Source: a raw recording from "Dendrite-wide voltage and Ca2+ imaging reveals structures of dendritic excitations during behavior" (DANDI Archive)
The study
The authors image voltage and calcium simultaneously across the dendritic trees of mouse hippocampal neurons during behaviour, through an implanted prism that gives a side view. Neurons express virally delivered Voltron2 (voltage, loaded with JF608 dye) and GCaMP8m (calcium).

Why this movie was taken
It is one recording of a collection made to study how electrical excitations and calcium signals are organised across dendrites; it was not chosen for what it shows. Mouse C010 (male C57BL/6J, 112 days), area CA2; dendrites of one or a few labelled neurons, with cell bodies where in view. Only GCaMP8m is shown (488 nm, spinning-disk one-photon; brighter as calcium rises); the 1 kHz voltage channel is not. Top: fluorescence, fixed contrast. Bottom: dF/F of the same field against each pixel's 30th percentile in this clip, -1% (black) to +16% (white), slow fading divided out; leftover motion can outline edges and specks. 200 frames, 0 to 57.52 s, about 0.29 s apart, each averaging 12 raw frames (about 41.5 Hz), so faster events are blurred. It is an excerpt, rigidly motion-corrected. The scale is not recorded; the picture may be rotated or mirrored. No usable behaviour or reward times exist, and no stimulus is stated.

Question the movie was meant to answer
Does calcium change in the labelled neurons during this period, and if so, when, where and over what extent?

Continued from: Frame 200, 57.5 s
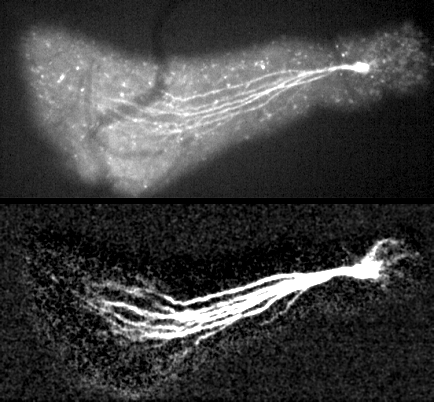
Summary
The labelled cell is probably a CA2 pyramidal neuron: a soma with a short apical trunk that splits into several long branches, as in other CA2 cells (PMC4270080), and fine basal dendrites. In such cells, spikes and synaptic depolarisation open calcium channels, and pumps and buffers then clear the calcium. GCaMP8m reports the calcium, not the voltage.

The neuron spent most of the time near baseline, with burst-like calcium events at 15.0, 17.1, 20.8 and 42.8 s. Each loaded the soma and proximal apical dendrites most strongly, faded before or near the vessel, and largely cleared within about half a second. These were probably brief spike bursts or complex spikes travelling back into the tree. A fifth event began at 56.9 s and was still growing at 57.5 s, when it filled nearly the whole visible arbor, which suggests stronger or longer excitation.

Other processes lit up while this soma was quiet. Branched dendrites crossing the neuron's tree did so at 18.2 s, and a blurred source at the tissue margin, with a thin crossing process, at 27.5 to 28.3, 30.3 and 34.1 s. They probably belong to one or more other labelled cells. Tissue shifts and changes around vessels occurred throughout, but did not light the connected tree.

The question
Yes, calcium changes clearly in the labelled neuron. Four soma-weighted events reach several daughter branches and last one or two frames each; a far larger one spreads over almost the entire visible tree in the last three frames. No other burst of comparable size occurs in any frame.

Calcium probably also changes locally, apart from the soma. The clearest cases are the crossing dendrites at 18.2 s and the marginal source. Less certain are a process beside the vessel at 14.7 to 15.0 s and weakly at 22.0 s, which first lit before the soma, and a small spot beside a daughter dendrite at 11.5 to 11.8 s. None of these can be assigned securely to the neuron's own branches. Small or brief events could still be hidden by noise, averaging or movement. Initiation site, true amplitude and the last event's duration remain unknown.

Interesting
1. Calcium invasion of the distal tree differs greatly between events. At 57.2 s the soma had risen about as much as at 15.0 s, yet the middle and distal branches had risen more. Dendritic calcium or NMDA spikes may have joined backpropagating spikes, or the burst may simply have been longer. The difference in extent is clear; the mechanism is a guess. The paired voltage recording could separate these, as could local NMDA-receptor block.

2. Processes crossing the tree have their own calcium events. Their oblique course and the quiet soma favour other neurons, but independent distal dendritic events occur in CA3 pyramidal cells (PMC13475495). Confidence is high that most are separate from the somatic bursts, and moderate on which cell they belong to. Tracing the cells in a structural stack, and checking their voltage, would settle it.

3. Three of the neuron's events fell within six seconds, from 15.0 to 20.8 s, with only two more in the rest of the clip. This could reflect place, social or state-dependent input, or chance. Confidence is low with five events. Longer recordings with tracked behaviour and hippocampal rhythms would test it.

4. The distal neuropil haze and vessel signals changed without matching the neuron's calcium; one small vessel lit up repeatedly, as at 5.5 and 47.4 s. Changes in blood content or vessel calibre may be responsible, though refocusing is at least as likely for the haze. Confidence in a vascular cause is low. A calcium-insensitive fluorophore and a labelled plasma dye would distinguish these from neuropil calcium.

